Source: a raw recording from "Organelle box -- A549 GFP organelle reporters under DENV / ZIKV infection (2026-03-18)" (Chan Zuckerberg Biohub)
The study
Live A549 human lung adenocarcinoma cells, each well carrying one GFP-tagged organelle marker, were imaged in 3D every 6 h on a spinning-disk confocal in two uninfected wells, a Dengue-infected well and a Zika-infected well. The collection allows organelles to be compared across these conditions.

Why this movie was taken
It is one field of an uninfected control well (B4), one of 17 uninfected fields with this marker. Left panel: GFP-tagged ATG101, a marker for autophagosome formation sites, as the archive's maximum projection, which may not span the cells' whole depth; shown at reduced size, gamma 0.7, fixed contrast, and the brightest parts can saturate. Right panel: label-free phase of the same field, one plane, reconstructed from brightfield. No channel reports infection. 0.353 µm per pixel. Only 4 frames, at 0, 6, 12 and 18 h after the first frame, so cells can move, divide or detach unseen between frames. No correction for bleaching, drift or focus was added. Nobody chose the field for what it shows.

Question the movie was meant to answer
How are the ATG101 signal and the cells' shape, number and position arranged in uninfected cells, and do they change over 18 h, as a baseline for the infected wells?

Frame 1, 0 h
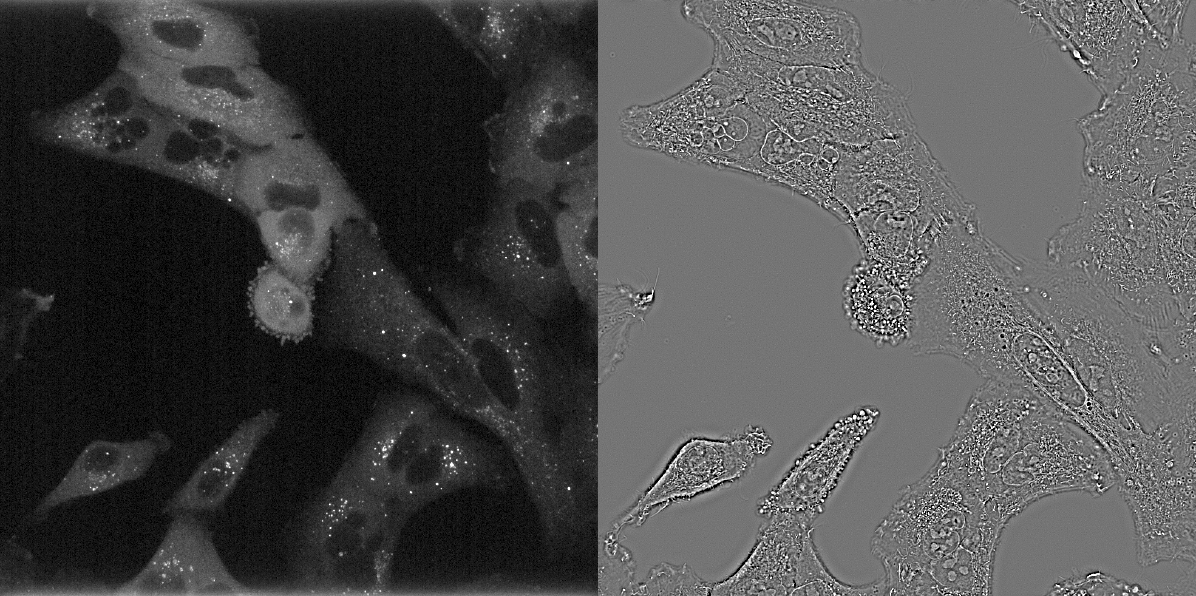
The GFP-ATG101 in these A549 lung adenocarcinoma cells marks part of the machinery that starts autophagy. From other work, ATG101 pairs with ATG13 in the ULK1 complex with FIP200. When nutrients are plentiful, mTORC1 restrains the complex and much of it stays in the cytosol; starvation or damage gathers it into puncta near the ER, where autophagosomes begin. Dengue and Zika can disturb this pathway, so this uninfected field shows how far ATG101 and cell behaviour vary without virus.

At 0 h, most ATG101 is diffuse in the cytoplasm and low in nuclei, which appear as dark ovals. Many cells also carry puncta, often clustered beside the nucleus, consistent with basal initiation. Some may instead be aggregates or autofluorescent lysosomes; one time point cannot show turnover. Puncta number and diffuse level differ between neighbours, probably through differences in expression and cell thickness.

The cells form flat, adherent islands with open substrate between them, plus a few spindle-shaped cells. Two cells in the upper island contain several rounded signal-free compartments, either vacuoles or fragmented nuclei. At that island's edge, one compact cell is covered in small surface protrusions; it could be dividing, loosely attached or dying, and later frames may help distinguish these.

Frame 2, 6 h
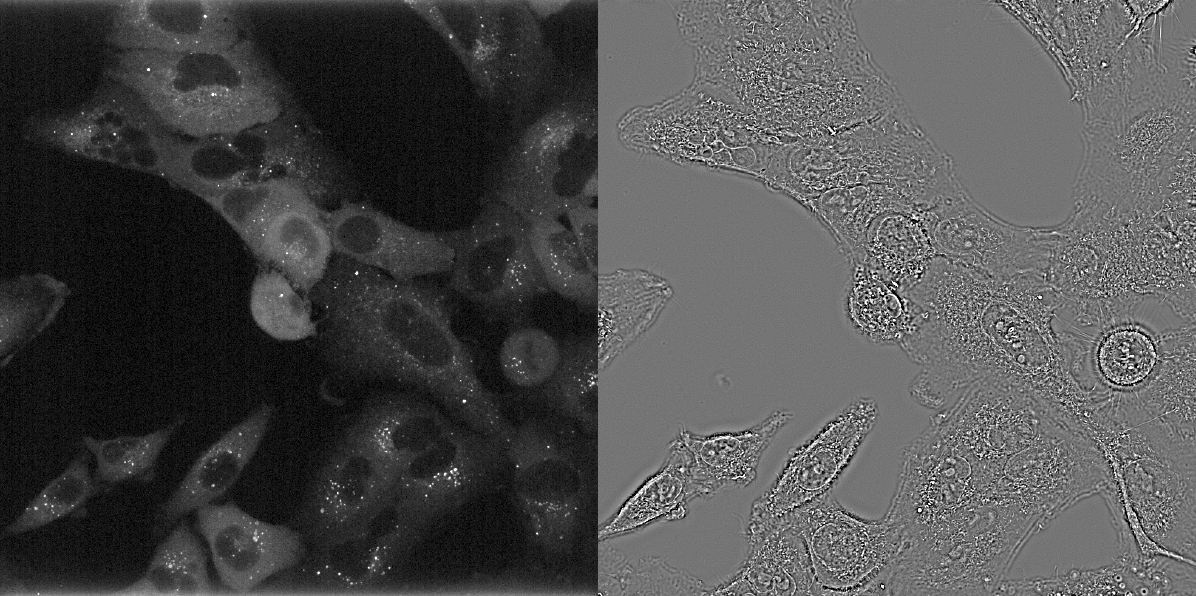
The uninfected cells keep cycling and migrating while ATG101 stays in its basal pattern. One cell in the right-hand group has rounded up, and ATG101 fills it except for a faint central dark band. This suggests mitosis, with the nuclear envelope broken down and chromosomes excluding the protein. Several puncta persist on one side. Whether they are active is open: other work disagrees on mitosis, with CDK1 reported to repress autophagosome formation [PMC7138195] or, through ULK1 and ATG13, to promote autophagy [PMC7282624]. They could also be leftover assemblies or aggregates.

Cells now cover about 68% of the field, up from 61%, and have closed part of the gap between the islands, where an elongated cell now reaches the right-hand group. Two small cells sit where one spindle-shaped cell was, either daughters or a migrant beside it.

The compact cell has lost its surface protrusions and remains attached and undivided, which weakens the mitosis reading; stress or loose attachment remain possible. The multi-compartment cells survive, arguing against apoptotic nuclear fragmentation. Elsewhere, perinuclear puncta clusters persist without a field-wide rise, though 6 h sampling cannot show individual turnover.

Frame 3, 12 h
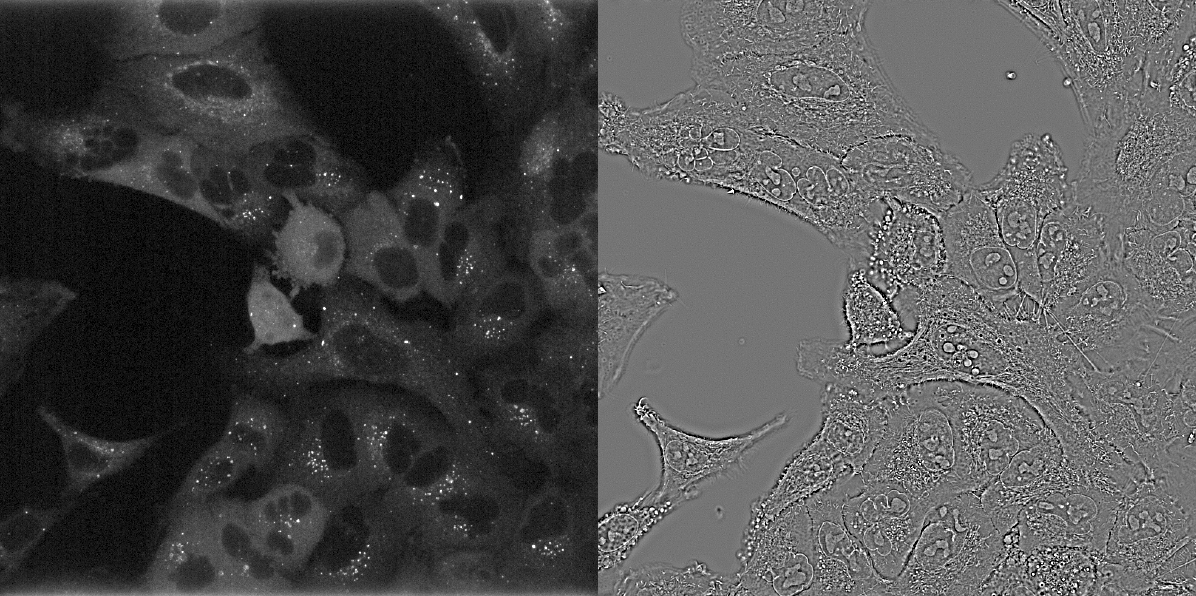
The uninfected cells keep growing and joining, now covering about 77% of the field, while ATG101 stays in its basal arrangement. The rounded cell has gone, and two closely paired nuclei, one round and one elongated, lie in flat cytoplasm near its former site with one cluster of ATG101 puncta beside them. They are plausible daughters, or one binucleate cell; 6 h gaps hide the division itself.

Lower cells have packed into a more continuous sheet, apparently taking in one of the spindle-shaped cells. Two nuclei now lie where that cell had one, through division or a neighbour moving in. The large cell above the sheet has shifted and now arches around its border. Cells between the upper islands have more nuclei and extend into open substrate, through division, migration or both.

The compact cell has become angular with anchored corners, while its slightly dimmer neighbour has retracted, gained spiky edges that are probably retraction fibres, and lost most of its perinuclear puncta. Both survive, so these shapes look like changing adhesion.

Multi-compartment cells persist, and phase shows nucleolus-like bodies in some compartments, favouring lobed or multiple nuclei over vacuoles there. Elsewhere puncta remain clustered by nuclei without a field-wide rise, giving no sign of broad autophagy induction as the cells crowd.

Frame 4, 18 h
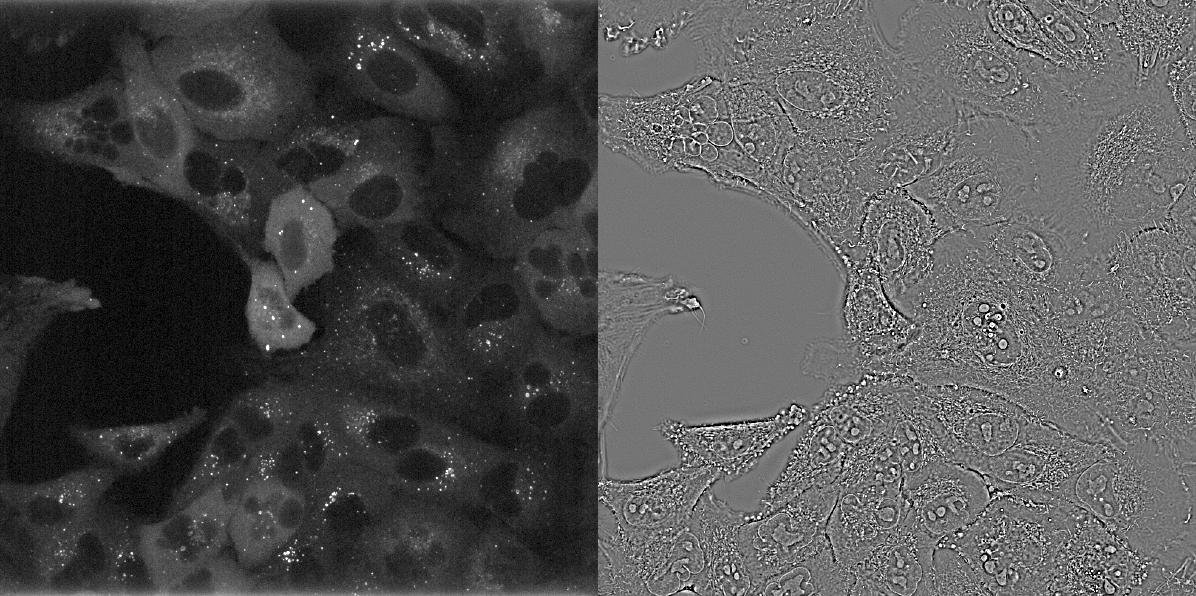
The uninfected cells have closed most of the upper gap: flat cells with oval nuclei now lie where bare substrate was, so the upper islands, already bridged below, join along most of their facing edges. Cells cover about 87% of the field, up from 77%. Spreading and migration probably did most of this, though unseen divisions may have contributed. The left-hand gap stays open but is narrower. The large cell that arched over the lower sheet has flattened into the space above it, and the spindle-shaped cell has drawn in near the sheet's edge.

The compact cell's neighbour has lost its spiky edges and spread into a polygon pressed against it, which supports reversible adhesion changes over death. The brightest ATG101 puncta have increased in both cells, from about two to seven in the compact cell and from none to four in its neighbour. This could be local autophagy initiation or aggregation in high expressers, or puncta becoming easier to resolve as the cells flatten.

Elsewhere ATG101 remains diffuse with perinuclear clusters, and lobed or multi-compartment cells survive. This baseline therefore includes crowding, shape change and strong cell-to-cell variation without a field-wide puncta rise; four time points cannot measure autophagic flux.

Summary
ATG101 belongs to the ULK1 complex, which in other work gathers near the ER to start autophagosomes. In these uninfected A549 cells, it stayed mostly diffuse in the cytoplasm and low in nuclei, with puncta clustered beside many nuclei from 0 to 18 h. This fits basal autophagy initiation, although some puncta may be aggregates or autofluorescent lysosomes.

Meanwhile, the cells went from islands toward a sheet, covering about 61, 68, 77 and 87% of the field in turn. At 6 h they bridged part of the gap between the upper islands, and one cell had rounded, probably in mitosis. By 12 h it had gone, leaving two paired nuclei near its site as plausible daughters, and the lower cells had packed together. By 18 h the upper gap was mostly closed, probably through spreading and migration with some unseen divisions, while the left-hand gap narrowed but stayed open. Two bright, compact neighbours changed shape repeatedly but survived. At 18 h both carried more large, very bright puncta, though not more puncta in total than at 0 h.

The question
The movie answers partly. All four frames show diffuse cytoplasmic ATG101, low nuclear signal and perinuclear puncta that vary strongly between neighbours. Bright puncta per 1,000 µm² of cell-covered area were about 5.5, 4.3, 5.0 and 4.9, so their total rose only with the covered area. Cell arrangement does change: the 6, 12 and 18 h frames show progressive crowding and gap closure, and more cells occupy the field. Two other uninfected fields, one from this well and one from another, likewise filled in without a sustained rise in puncta density. Without tracking, division and entry from outside cannot be separated. No death is evident, but a cell could detach unseen. As a baseline, it warns that crowding, rounding and puncta-rich cells occur without virus. A few fields and 6 h sampling cannot establish turnover, flux or the wells' full range.

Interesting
1. Cells with lobed or multiple nuclei persist in the upper island, and others are visible in the lower sheet at 12 h and on the right at 18 h. Failed cytokinesis or chromosome missegregation could produce them. I am fairly confident of the nuclear shapes, except where compartments may be vacuoles, and unsure of the cause. A DNA and lamin stain, with imaging every few minutes through division, would test this.

2. The two bright neighbours gain large puncta by 18 h, after the upper one had lost most of its perinuclear cluster by 12 h. High expression may drive ATG101 aggregation, or stress may start autophagy there. Confidence in the change is moderate, and low in its cause. Costaining for FIP200, WIPI2 and LC3, comparison with endogenous ATG101, and ULK1 inhibition would help separate these.

3. The rounded cell at 6 h keeps puncta on one side, although other work disagrees on whether CDK1 represses [PMC7138195] or promotes [PMC7282624] autophagy in mitosis. If the puncta are stable, division could share them unequally, as reported for lysosomes in human neural stem cells [PMC8836802]. Mitosis is likely; unequal inheritance is a guess. Rapid 3D imaging with a chromosome marker, counting puncta in each daughter, would test it.

